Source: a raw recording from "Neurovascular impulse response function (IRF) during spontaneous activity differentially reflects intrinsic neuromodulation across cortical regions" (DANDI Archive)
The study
The authors use widefield imaging of dorsal cortex in awake, head-fixed mice to ask whether the coupling between spontaneous neuronal activity and haemodynamics depends on neuromodulation. Pupil, whisking and body movement track arousal.

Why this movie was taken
It is one resting-state recording of many, not chosen for its content; others include a mutant-sensor control and noradrenergic receptor blockade. Female Thy1-jRGECO1a mouse Thy1_301, implanted cannula, window over one hemisphere, anterior up (may be rotated or mirrored). Left: population neuronal calcium (jRGECO1a). Middle: norepinephrine (GRAB-NE). Right: total haemoglobin (blood volume, from reflectance; dilating vessels brighten). All show the same field; grey is each pixel's clip median, brighter is more. Black is outside exposed cortex. Clip 0 to 54 s, 181 frames, 0.3 s apart; the middle and right panels are sampled every 0.6 s with one interpolated frame between. No stimulus. Pupil is above its recording median (16%) throughout, largest near 18-20 s and 40-48 s; movement also peaks around these times. Fluorescence was corrected for haemoglobin absorption, but vessel artefacts can remain; motion and bleaching were not corrected by the clip makers. Single cells are not resolved; spatial scale unknown.

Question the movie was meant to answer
How do calcium, norepinephrine and blood volume vary over cortex and time, and in relation to each other and to arousal, without a stimulus?

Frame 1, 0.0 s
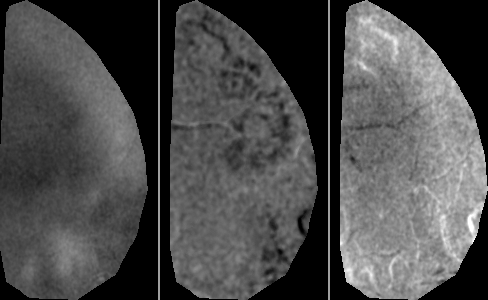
The dorsal cortex of this awake mouse is a sheet of excitatory neurons, supplied by pial arteries and crossed by noradrenergic axons from the locus coeruleus. Three readouts are followed together. jRGECO1a calcium reports summed population spiking and dendritic or axonal activity, GRAB-NE reports extracellular norepinephrine, and total haemoglobin reports blood volume. In other work, local activity dilates arterioles over about a second or more, while norepinephrine, which rises with arousal, can constrict vessels and change neuronal excitability. The recording asks whether blood volume simply follows neurons or also depends on this neuromodulator.

At the start, cortical activity is uneven. Calcium is lowest across central and medial cortex, higher along the lateral margin and highest in posterior patches, probably visual areas, so regions are not active in unison. Norepinephrine shows no comparable regional pattern and is low across the sheet, about 1.5% below its clip median. Its branching lines follow vessels and are probably residual haemoglobin artefact, but the dark lateral mottling lies in tissue between vessels, so uneven sensor or uneven absorption correction is as likely as local release. Blood volume is above its median over frontal, lateral and posterior cortex, with several surface vessels especially full, and near its median centrally and medially. This only loosely matches the calcium map, and one frame cannot show timing.

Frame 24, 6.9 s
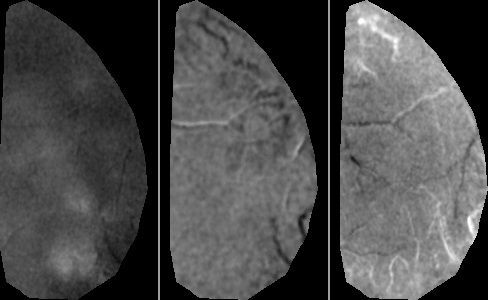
Cortical populations keep switching on and off within about a second, at times together, while blood volume changes less regionally. Calcium fell across most of the sheet by 1.2 s and reached a deep, almost sheet-wide low at 3.0 s, with posterior cortex quietest. A small anterolateral patch lit up at 3.6 s, then central and posterior populations rose together within 0.3 s at 3.9 s. Posterior cortex stayed active to 4.5 s, was suppressed at 5.7 s, and is active again now as lateral cortex dims. These bursts probably reflect internally driven recurrent and thalamocortical input.

Central pial vessels held less blood around 1.2 s, while frontal and posterior ones stayed full. Blood volume rose and fell several times over much of the sheet, and the lateral branch of the transverse vessel stood out again by 6.0 to 6.9 s, so pairing it with one lateral burst is weak evidence for delayed dilation.

Norepinephrine stayed well below its median, lowest near 3.0 and 4.8 s at about 2.6% below, and recovered to about 0.6% below by 6.6 s, broadly and without following the calcium patches. The lateral mottling changed in depth but not in place, as a fixed property of that tissue would.

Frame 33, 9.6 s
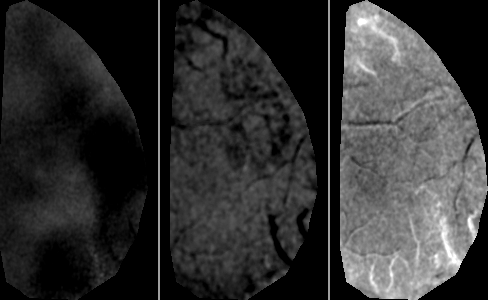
Cortical populations went through a large lateral burst followed by widespread silence, while norepinephrine fell almost everywhere. After a small posterior focus fired at 7.2 s, calcium rose over medial cortex at 7.8 s with a sharp lateral border. The lateral field, probably somatosensory, then lit up at 9.0 s, had collapsed by 9.3 s, and at 9.6 s is among the quietest regions, along with a posterior patch. This rapid reversal suggests synchronous firing followed by inhibition or loss of shared excitatory drive.

Norepinephrine sank diffusely and steadily, from about 0.6% below its median near the start of the interval to 2.9% below now, with no matching lateral patch, which probably reflects reduced locus coeruleus release plus reuptake. The transverse vessel's flip from bright to dark is residual artefact, but the tissue between vessels dimmed too, even while central blood volume was low, so absorption alone is a poor explanation.

Blood volume was high at 7.2 s, dropped by 7.8 s, stayed low centrally until 9.0 s, then recovered over most of the sheet, with posterior vessels full. Recovery so widespread cannot be credited to the lateral burst; waning norepinephrine constriction is possible but unproven.

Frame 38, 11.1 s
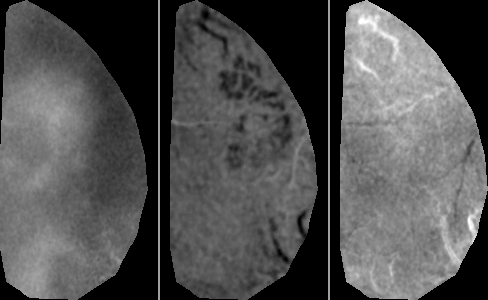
Central cortex has broken the widespread silence. Calcium rose there by 9.9 s, probably in motor and adjoining somatosensory areas, while the lateral field stayed quiet after its burst. This central population remained the most active through 10.8 s, when a lateral band also fired briefly. By 11.1 s the band has dimmed and medial and posterior populations, silent 0.3 s earlier, have joined the central one.

Norepinephrine climbed back diffusely over about a second, to about 1.5% below its median, probably from renewed locus coeruleus release. The transverse vessel's dark-to-bright flip is residual artefact. The lateral mottling deepened slightly as blood filled that tissue, although norepinephrine was rising, which points to incomplete haemoglobin correction there.

Blood volume rose across most of the sheet between 10.2 and 10.8 s. By 11.1 s central and frontal tissue and the transverse vessel's lateral branch hold it while posterior tissue eases. The central part fits delayed neurovascular coupling, roughly 1 s after central firing, but the shared rise does not. Blood volume rising with norepinephrine argues against immediate, uniform constriction, though a slower effect remains possible.

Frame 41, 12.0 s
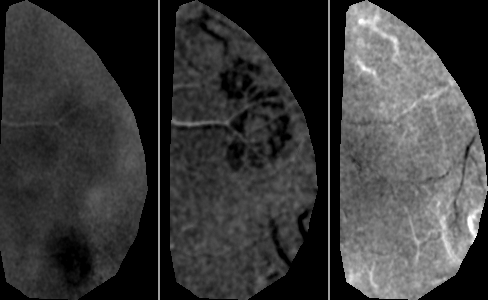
Central and posterior populations have shut down almost together, ending the multi-region burst. Calcium collapses over most of the sheet within 0.3 s of 11.1 s, too fast for slow neuromodulatory withdrawal alone and more like loss of shared recurrent or thalamocortical drive. A small anterolateral focus fires alone at 11.7 s and is gone by 12.0 s. Posterior cortex, probably visual, falls into another deep trough, much like those at 3.0 and 9.6 s, leaving only weak activity on its lateral side.

Norepinephrine slips back diffusely by 12.0 s, less patterned than calcium. The transverse trunk brightens in both fluorescence signals where blood volume is low, supporting absorption artefact there. Its lateral branch also brightens but is full of blood, so simple under-correction does not fit everywhere.

Posterior branching vessels fill about 0.9 s after that region's burst, as its neurons fall silent, consistent with delayed dilation. Midcortical tissue stays low and the lateral margin vessel loses blood; delayed constriction after the norepinephrine rise could contribute, but is unproven.

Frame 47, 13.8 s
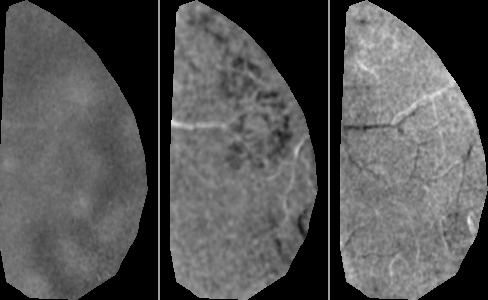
Cortical activity is rebuilding region by region after the shutdown. An anterolateral population fires at 12.3 s, anteromedial and central cortex rises at 12.6 s, and calcium sags at 12.9 s, leaving small medial foci. Central cortex recovers at 13.2 s, a midposterior focus follows at 13.5 s, and activity is widespread by 13.8 s. Posterior cortex, mostly quiet until then, rejoins last, suggesting recurrent or thalamic drive re-engages regions separately.

Norepinephrine rises diffusely by 12.6 s, from about 2.7% to 0.9% below its median, as blood volume falls almost everywhere. So quick a jump could be partly absorption or noise, but norepinephrine stays raised after blood volume rebounds at 13.2 s, so some release is probably real. The lateral mottling fades during the dip and returns with the rebound, supporting incomplete haemoglobin correction in that tissue.

So brief and global a dip could reflect constriction, but also movement or pressure. The transverse vessel's lateral branch refills as part of the sheet-wide rebound at 13.2 s, so it says little about the anterolateral firing. Posterior branches then lose blood after their region's silence, which fits delayed neurovascular coupling.

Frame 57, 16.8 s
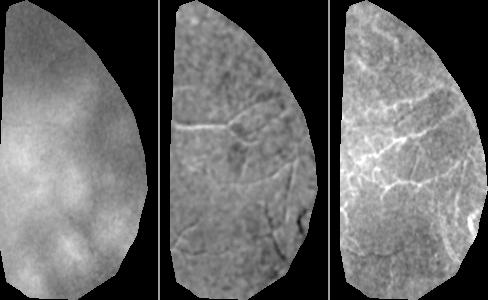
A medial and central population has produced the strongest, longest burst so far, and its blood supply is now dilating. A posteromedial focus fires at 14.1 s, then calcium surges by 15.3 s over medial midcortex, probably motor, somatosensory and retrosplenial areas. It peaks near 15.6 s, eases at 16.2 s, then spreads posteriorly by 16.8 s as visual foci rejoin. Sustained recurrent or thalamic drive as arousal builds is likely.

Blood volume is low centrally at 15.3 to 15.6 s and jumps by 16.2 s, less than a second after the peak. The jump has a sheet-wide part, strong in frontal vessels with little matching calcium, which then subsides. Midcortex instead keeps filling, and a branching medial network is full by 16.8 s while posterior tissue is back nearer its median. This sustained local part is the clearest neurovascular coupling yet. These branches look arteriolar; the transverse vessel I tracked may instead be a vein, weakening those pairings.

Norepinephrine has climbed slowly since 12 s to near its median, so the dilation develops during a gentle rise. Its plunge at 16.2 s, recovered by 16.8 s, mirrors the blood-volume jump with vessels inverting, so it is probably movement or absorption artefact.

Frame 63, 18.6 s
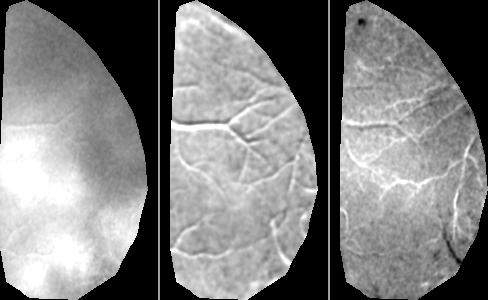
The cortex has entered an arousal-linked state, near the pupil and movement peak, with strong, sustained firing. Medial and central foci ignite at 17.4 s and merge by 17.7 s into a midcortical surge stronger than the earlier one, joined by a posterolateral population, probably auditory or lateral visual. The main visual area is already active, and by 18.6 s it and the posteromedial edge, which lagged, become intense. Frontal and lateral fields rise only about 2 to 3%, against 9 to 10% in midcortex, so arousal or movement recruits regions unequally.

Norepinephrine, which had crept up to just above its median by 18.0 s, rises another 1.5% across the whole sheet by 18.6 s, nearly a second after the calcium surge. Locus coeruleus release plausibly contributes, but paired bright and dark vessel edges indicate brain movement, so the size of this step is uncertain.

Central arterioles stay full and nearby tissue holds about 3 µM above its median, consistent with sustained neurovascular drive. Blood volume sags across much of the sheet at 18.6 s, most in frontal tissue, which still stays above its median; norepinephrine constriction is possible, but near-simultaneity and movement leave this unproven.

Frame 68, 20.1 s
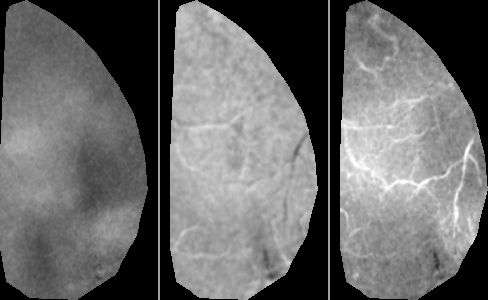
The arousal-linked burst is ending region by region while its blood-volume response continues. Calcium eases across medial and posterior cortex from 18.9 s. A visual focus outlasts its neighbours to 19.2 s, and a central-anterior population, probably sensorimotor, flares again at 19.5 s. By 20.1 s the sheet-wide signal has fallen to about a quarter of its peak. Lateral, frontal and posteromedial cortex are near their medians, and moderate activity remains medially and posterolaterally, suggesting that shared recurrent or thalamic drive is fading.

Norepinephrine stays diffusely about 1.5% above its median as calcium collapses. The paired vessel edges largely fade by 19.2 s, yet the elevation persists, so a real, slower locus coeruleus signal now looks more likely than movement alone.

Central arterioles and surrounding tissue are fullest around 19.2 to 19.8 s, after their neurons peaked, then ease slightly, as delayed neurovascular coupling predicts. Posterior tissue also rises to about 1 µM above its median at 19.2 to 19.8 s, but by only a few tenths more than before its intense burst and a third as much as midcortex. A weaker local vascular response or noradrenergic restraint could explain this, but norepinephrine is no higher there than elsewhere.

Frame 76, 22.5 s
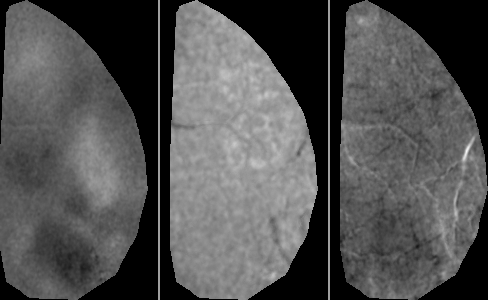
The arousal-linked state is unwinding, and blood volume falls from well-filled to its median or below over most of the cortex. Central arterioles and nearby tissue are still full at 20.4 s but lose most of the excess by 21.0 s, about a second after their neurons fell silent. A posterolateral bed stands out around 20.4 to 21.0 s as its neurons fall silent, consistent with delayed coupling, then drains. Posterior tissue drops below its median by 21.0 s, earlier and further than midcortex.

Norepinephrine stays diffusely elevated through 21.6 s and eases by 22.5 s. Blood volume thus falls about 2 s after norepinephrine rose, which fits delayed constriction, but fading neuronal drive explains the central loss as well. Paired edges along the transverse vessel suggest some brain movement.

Calcium is low almost everywhere at 21.0 s. A brief pulse then crosses most of the sheet at 21.3 s, frontal, medial and posterior alike, and is spent by 21.6 s, when only a posterior visual focus and a few patches remain. A lateral, probably somatosensory, population ignites by 22.5 s with weaker frontal activity. Local firing restarts while blood volume is low.

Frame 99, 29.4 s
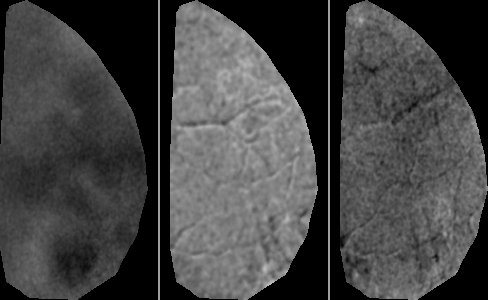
Local populations keep firing in turn, while cortex-wide vascular dips override much of the regional pattern. Calcium moves from lateral cortex to a moderate anteromedial, probably sensorimotor, burst with posterolateral activity at 23.4 to 23.7 s, contracts to a lateral focus at 24.9 s and broadens by 25.8 s. A stronger medial focus fires with a visual one at 26.1 s, and medial cortex again at 27.0 s, before widespread quiet with a posterior visual trough by 29.4 s.

Blood volume falls over 1 µM below its median almost everywhere by 23.4 s, rebounds sheet-wide by 24.0 s, and falls again, further, by 25.8 s. The first rebound is as large laterally as medially, so local firing is not needed to explain it; a posterolateral bed stays fuller at 24.6 s. After the second dip medial tissue regains more than twice as much as frontal or lateral tissue by 27.0 s, about 0.9 s after its focus fired, as coupling predicts.

Norepinephrine is modestly raised during the second dip. Posterolateral vessels mirror between the two signals, marking absorption artefact, but norepinephrine stays raised to 28.2 s after blood volume rebounds, so some release is probably real. This resembles the 12.6 s dip; noradrenergic constriction is plausible, though movement could contribute.

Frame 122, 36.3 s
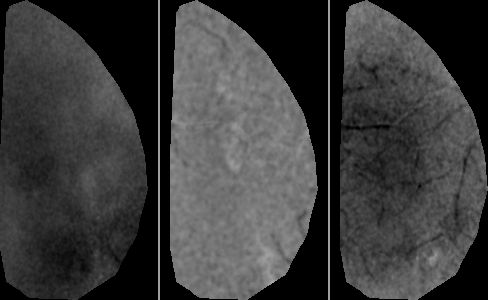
Cortical populations alternate between local bursts and brief, weak, widespread pulses, then quiet, as midcortical vessels lose blood. Anterolateral neurons fire at 30.6 s, a pulse crosses most of the sheet at 30.9 s, and a lateral strip and posteromedial focus are active at 31.8 s beside a renewed posterior visual trough. By 33.0 s activity is lateral and posterior. Calcium rises broadly to its median at 33.9 s, is nearly uniform at 35.1 s, then sags medially and posteriorly by 36.3 s; shared thalamic or recurrent drive probably engaged the sheet briefly.

Blood volume plunges almost everywhere at 30.0 s, its lowest so far, and the lateral norepinephrine mottling turns bright; blood volume rebounds at 30.6 s, and the mottling turns dark as norepinephrine drops. Relief of constriction fits, but the simultaneous inversion points to absorption or movement. A second norepinephrine drop at 33.6 s has little blood-volume counterpart.

Blood volume then declines, and central tissue and fine branches are depleted by 36.3 s, while frontal and lateral tissue holds more. Medial neurons were mostly quiet, so weak local drive could explain this; norepinephrine, near its median and diffuse, cannot explain the regional contrast alone.

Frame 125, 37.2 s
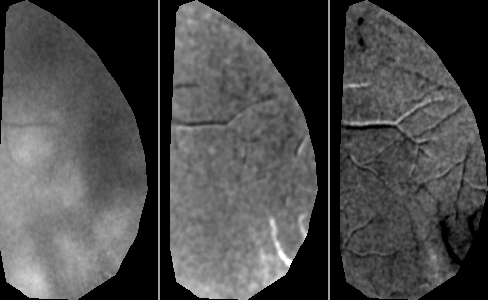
A large, selective burst breaks the quiet, apparently as the animal moves. Only weak mid- and posterolateral foci are active at 36.6 to 36.9 s, and then within 0.3 s medial, central and posterior populations fire together by 37.2 s. The strongest are just behind the transverse vessel, probably sensorimotor, and at the posteromedial edge, probably retrosplenial or medial visual. Lateral cortex stays low, as in the 18 s surge, but posterior cortex now joins without an obvious lag. So fast a recruitment suggests shared thalamic or recurrent drive, perhaps an early part of the arousal rise toward 40 s.

Paired bright and dark edges along the pial vessels indicate brain displacement. Blood-volume frames are too sparse to show whether movement preceded firing. Central tissue regains some blood from its 36.6 s low, too early to be a response to this burst.

Norepinephrine shows no clear sheet-wide surge; posterolateral vessels, bright there but dark in blood volume, are probably absorption or movement artefact. Release may lag or be masked.

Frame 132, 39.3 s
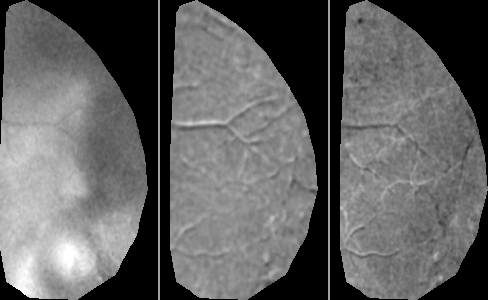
Arousal-linked drive is now sustaining medial cortex in repeated pulses, with central arterioles beginning to fill. Calcium peaks across midcortex at 37.5 s with a sharp lateral border. Part of posterior visual cortex falls into a trough by 37.8 s while central and posterolateral populations persist. Firing wanes by 38.1 s, returns over medial and posterior cortex at 38.4 s, dips at 38.7 s, then re-ignites by 39.0 s and intensifies by 39.3 s, strongest in a visual focus, probably through renewed thalamic and recurrent drive. Lateral cortex stays low.

Blood volume jumps almost everywhere by 37.8 s, too broadly to follow the burst, as norepinephrine dips. Posterolateral vessels invert oppositely in the two signals, so movement or absorption contributes. More selectively, midcortical and posteromedial tissue and branches hold their gain at 38.4 s, about a second after local firing, consistent with coupling, while frontal tissue falls back below its median.

Norepinephrine returns to its median by 38.4 s and is only about 0.4% above it at 39.0 s. That fits the delayed release I suggested but is small enough to be noise, so this filling does not test whether norepinephrine opposes dilation.

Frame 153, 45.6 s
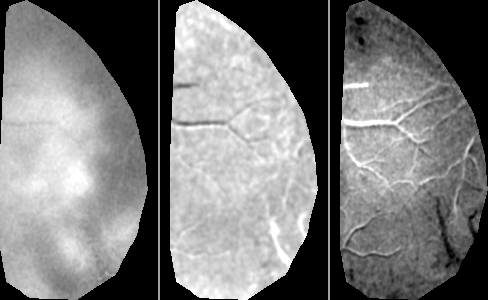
Norepinephrine reaches its highest level so far across the whole sheet, while midcortical neurons fire almost continuously and only midcortex keeps a strong blood supply. Medial neurons just behind the transverse vessel fire strongly from 40.2 to 41.1 s, subside to about half by 42.9 s, then burst again at 43.5 s, equally strongly. By 45.6 s activity has broadened across midcortex, strongest at its lateral edge, with a visual focus persisting. Calcium is sustained rather than higher than in the 18 s surge.

Norepinephrine climbs from under 1% above its median at 41.4 s to 2.6% at 45.6 s, outlasting individual bursts, as sustained locus coeruleus release would. Vessels invert between this signal and blood volume, marking absorption artefact, but the rise spans blood-rich and blood-poor tissue alike, so much of it is probably real.

Midcortical tissue fills by 40.8 s with the first burst, dips at 43.8 s and refills by 44.4 s, 0.9 s after the second. Frontal tissue is slightly below its median, posterior tissue close to it, and frontal and posterolateral vessels clearly depleted. Diffuse noradrenergic constriction overridden by local neuronal dilation could explain this split. The weak posterior supply beside an active visual focus shows that calcium alone does not predict supply, though movement may contribute.

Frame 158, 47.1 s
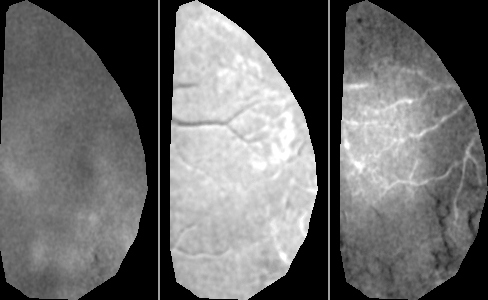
Midcortical neurons fire a final strong burst and then fall silent, while norepinephrine peaks and local blood volume stays high. Calcium peaks at 45.9 s on both sides of the transverse vessel, contracts to a medial focus by 46.8 s, and collapses almost everywhere by 47.1 s. Posterior visual foci last until 46.8 s. So abrupt an ending, starting while norepinephrine is still climbing to its clip maximum at 46.8 s, about 3% above median, points to lost recurrent or thalamic drive rather than noradrenergic withdrawal.

Fine branches and tissue around the burst are fullest at 46.8 s and still full at 47.1 s, as delayed coupling to the sustained firing predicts. Frontal and posterolateral vessels stay depleted, though the tissue around them is only near its median, under similarly raised norepinephrine, again fitting broad constriction overridden locally. Posterior foci are accompanied by little filling.

The transverse trunk no longer stands out at 46.8 s because tissue around it has become nearly as full, not because it has emptied, so this does not show whether it is a vein. The bright lateral mottling strengthens as lateral blood volume eases, so partial haemoglobin correction on top of the shared norepinephrine rise can account for it.

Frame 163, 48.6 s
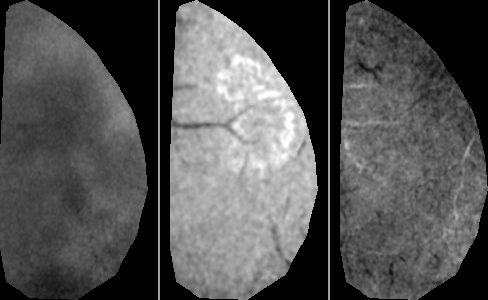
The midcortical blood supply drains after its neurons fall silent, ending the split between a full middle and its emptier surroundings. Tissue and fine branches, still full at 47.4 s, lose half their excess by 48.0 s and are back at their median by 48.6 s, while frontal and anterolateral tissue lies about 1 µM below. The loss begins within about a second of the calcium collapse, as fading neurovascular drive predicts. Diffuse norepinephrine eases but stays 1.5% above its median, so unopposed noradrenergic constriction may hasten it. The transverse trunk falls together with the tissue and shows up at 48.0 s only because its surroundings have dimmed, so it need not be a draining vein.

Calcium stays low, with a posterior visual trough at 47.7 to 48.0 s. A curved mid-lateral population fires at 48.3 s and is gone by 48.6 s, when frontal and anterolateral cortex rises weakly, so local firing is restarting.

The lateral norepinephrine mottling strengthens into ring-like patches as lateral blood volume falls and norepinephrine is still high, without matching calcium. Extra sensor gain and incomplete haemoglobin correction in that tissue would produce this without local release. Posterolateral vessels flip oppositely in the two signals, again indicating absorption artefact.

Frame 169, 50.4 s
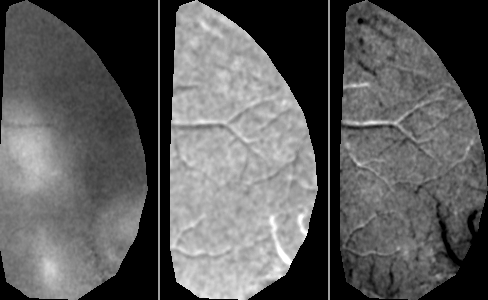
Medial and posterior populations re-ignite together after a brief quiet, again with signs of body movement. A lateral, probably somatosensory, focus fires at 49.2 s and is gone by 49.5 s, leaving midcortex deeply quiet until 49.8 s. Calcium then rises medially and posteriorly by 50.1 s as lateral cortex falls into a trough. By 50.4 s firing is intense just behind the transverse vessel, in a posteromedial visual focus and more weakly posterolaterally. The 37.2 s burst had the same layout, so shared thalamic or recurrent drive, perhaps movement-linked, probably recruits this network repeatedly.

Norepinephrine eases to slightly below its median by 49.8 s, then is raised about 2% everywhere at 50.4 s. Paired vessel edges in both this signal and blood volume indicate displacement, and posterolateral vessels invert, so renewed release is plausible but its size uncertain. The lateral ring-like mottling fades by 49.8 s as norepinephrine falls and lateral blood volume recovers, as expected if it follows both.

Midcortical tissue has not filled, as expected so soon after firing; the sharpened branches probably reflect displacement, not dilation.

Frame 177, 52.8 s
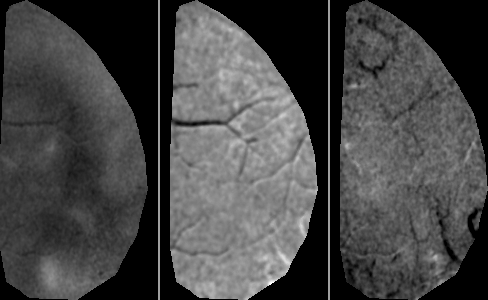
The medial and posterior bursts now get a blood-volume response of their own, which arrives as the neurons fall quiet and is then cut off by a sheet-wide dip. Medial calcium fades by 50.7 s and is gone by 51.3 s. A fine branching network and the tissue behind the transverse vessel are full by 51.0 s, about 0.6 s after the burst, and stay so to 51.6 s. Posterior visual tissue follows, more weakly, by 51.6 s, over a population already in a trough. Frontal tissue is depleted. This again suggests local coupling overriding broader noradrenergic constriction. At 52.2 s blood volume falls almost everywhere, most in frontal cortex, and has only partly recovered by 52.8 s; with norepinephrine high for nearly 2 s this fits delayed constriction, though movement or pressure could also do it.

Norepinephrine stays raised to about 51.9 s after the paired vessel edges weaken, supporting some real release, then eases. The lateral rings return from 51.3 s and are brightest at 52.2 s, with the blood-volume dip, and lateral neurons fire only at 51.6 to 51.9 s, so incomplete haemoglobin correction explains the rings better than firing or local release.

By 52.8 s calcium is low except in a posterior visual focus.

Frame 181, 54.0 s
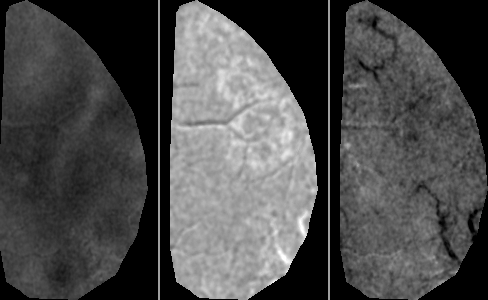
The cortex ends the clip in local, alternating firing while norepinephrine rises again as blood volume slips. A lateral, probably somatosensory, population joins the posterior visual focus at 53.1 s. Both are gone by 53.4 s, and a lateral focus returns at 53.7 s. By 54.0 s only a weak oblique anterolateral band remains, and the visual area is in a trough, so these are probably brief recurrent or thalamocortical events.

Medial tissue and the transverse vessel refill slightly by 53.4 s with little medial firing since 51 s, so this is recovery from the sheet-wide dip rather than local coupling. By 54.0 s blood volume falls again by a few tenths of a micromolar, and frontal and posterolateral vessels remain strongly depleted, as norepinephrine rises about 1.4% across the sheet. This again fits noradrenergic constriction, but the changes are small and simultaneous within the 0.6 s sampling, and paired edges along the transverse vessel suggest movement as well as absorption artefact. The lateral rings brighten as both signals would predict, without matching calcium.

Over the clip, blood volume follows local firing closely in medial midcortex, with a lag near 0.6 s, and poorly in frontal and lateral cortex; broad norepinephrine changes may explain part of the mismatch.

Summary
Excitatory neurons fire in regional bursts, arterioles supply blood partly in response, and locus coeruleus axons release norepinephrine diffusely. Until about 12 s norepinephrine is low, roughly 0.5 to 3% below its median, and calcium alternates between lateral, central and posterior cortex or pulses across the sheet, often within a second. As arousal builds, norepinephrine climbs, medial and central neurons fire strongly at 15.3 to 15.6 s, branches there fill by 16.8 s, and a larger surge follows at 17.7 to 18.6 s. Norepinephrine then rises further and outlasts the calcium, and blood volume falls to its median or below by 21 to 22.5 s. Weaker, mostly local activity follows, with brief sheet-wide blood-volume dips near 23, 26 and 30 s. Bursts return at 37.2 s and are almost continuous from 40 to 46 s. Norepinephrine peaks at 46.8 s, about 3% above its median, while midcortical vessels are full, frontal and posterolateral vessels depleted and posterior tissue near its median. Firing collapses at 47.1 s, and midcortical blood drains by 48.6 s. Another medial and posterior burst at 50.4 s fills local vessels by 51.0 s, before a sheet-wide dip at 52.2 s. The clip ends with weak calcium, raised norepinephrine and low blood volume.

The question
The movie answers partly. Calcium is regional and fast; norepinephrine is nearly uniform and slower; blood volume combines local and cortex-wide changes. In medial midcortex blood volume follows local calcium closely (r about 0.9 at a 0.6 s lag), but hardly in lateral cortex and not at all in frontal cortex. This strong coupling depends on the large arousal bouts; in a calmer recording of the same mouse it was at most about 0.4. Pupil tracks both norepinephrine and calcium (r about 0.85 for each), and movement tracks calcium (about 0.8), so their effects on vessels are hard to separate. Frontal blood volume runs opposite to norepinephrine (r about -0.65), as constriction would predict, but this vanishes once slow trends are removed, so drift could produce it. In other work, sheet-wide haemodynamic fluctuations correlated with pupil size [PMC4922613], and removing noradrenergic neurons both weakened and enhanced local vascular responses [PMC10923894]. A well-supplied midcortex among emptier surroundings fits local dilation overriding broad constriction. Norepinephrine changes lasting seconds exceed those of a mutant sensor in another mouse, but sub-second jumps are not clearly larger, and one unperturbed recording cannot show that norepinephrine causes constriction.

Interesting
1. The lateral norepinephrine mottling lies between vessels, is dark at 0 and 13.2 s, bright when blood volume plunges at 30.0 s, and brightest at 48.6 and 52.2 s. The shared norepinephrine signal and, inversely, local blood volume together explain about 90% of its changes, and smaller patches in the same area behave similarly in another recording of this mouse. Locally high sensor gain with incomplete haemoglobin correction is therefore more likely than local release. Confidence is moderate. Histology of sensor expression and a mutant sensor in this area would test it.

2. Frontal and posterolateral vessels are full at 0 s and depleted at 54.0 s, while midcortical vessels fill at 40.8 to 47 s. Vessel territories may differ in noradrenergic sensitivity or local drive. Confidence is moderate in the pattern, low in the cause. Identifying arteries and veins and blocking adrenergic receptors would help.

3. Medial and posterior neurons are recruited together at 18.6, 37.2 and 50.4 s, with lateral cortex rising little or not at all, which suggests a recurring arousal- or movement-linked network. Confidence is moderate. Aligning many movement onsets and silencing candidate thalamic inputs would test it.

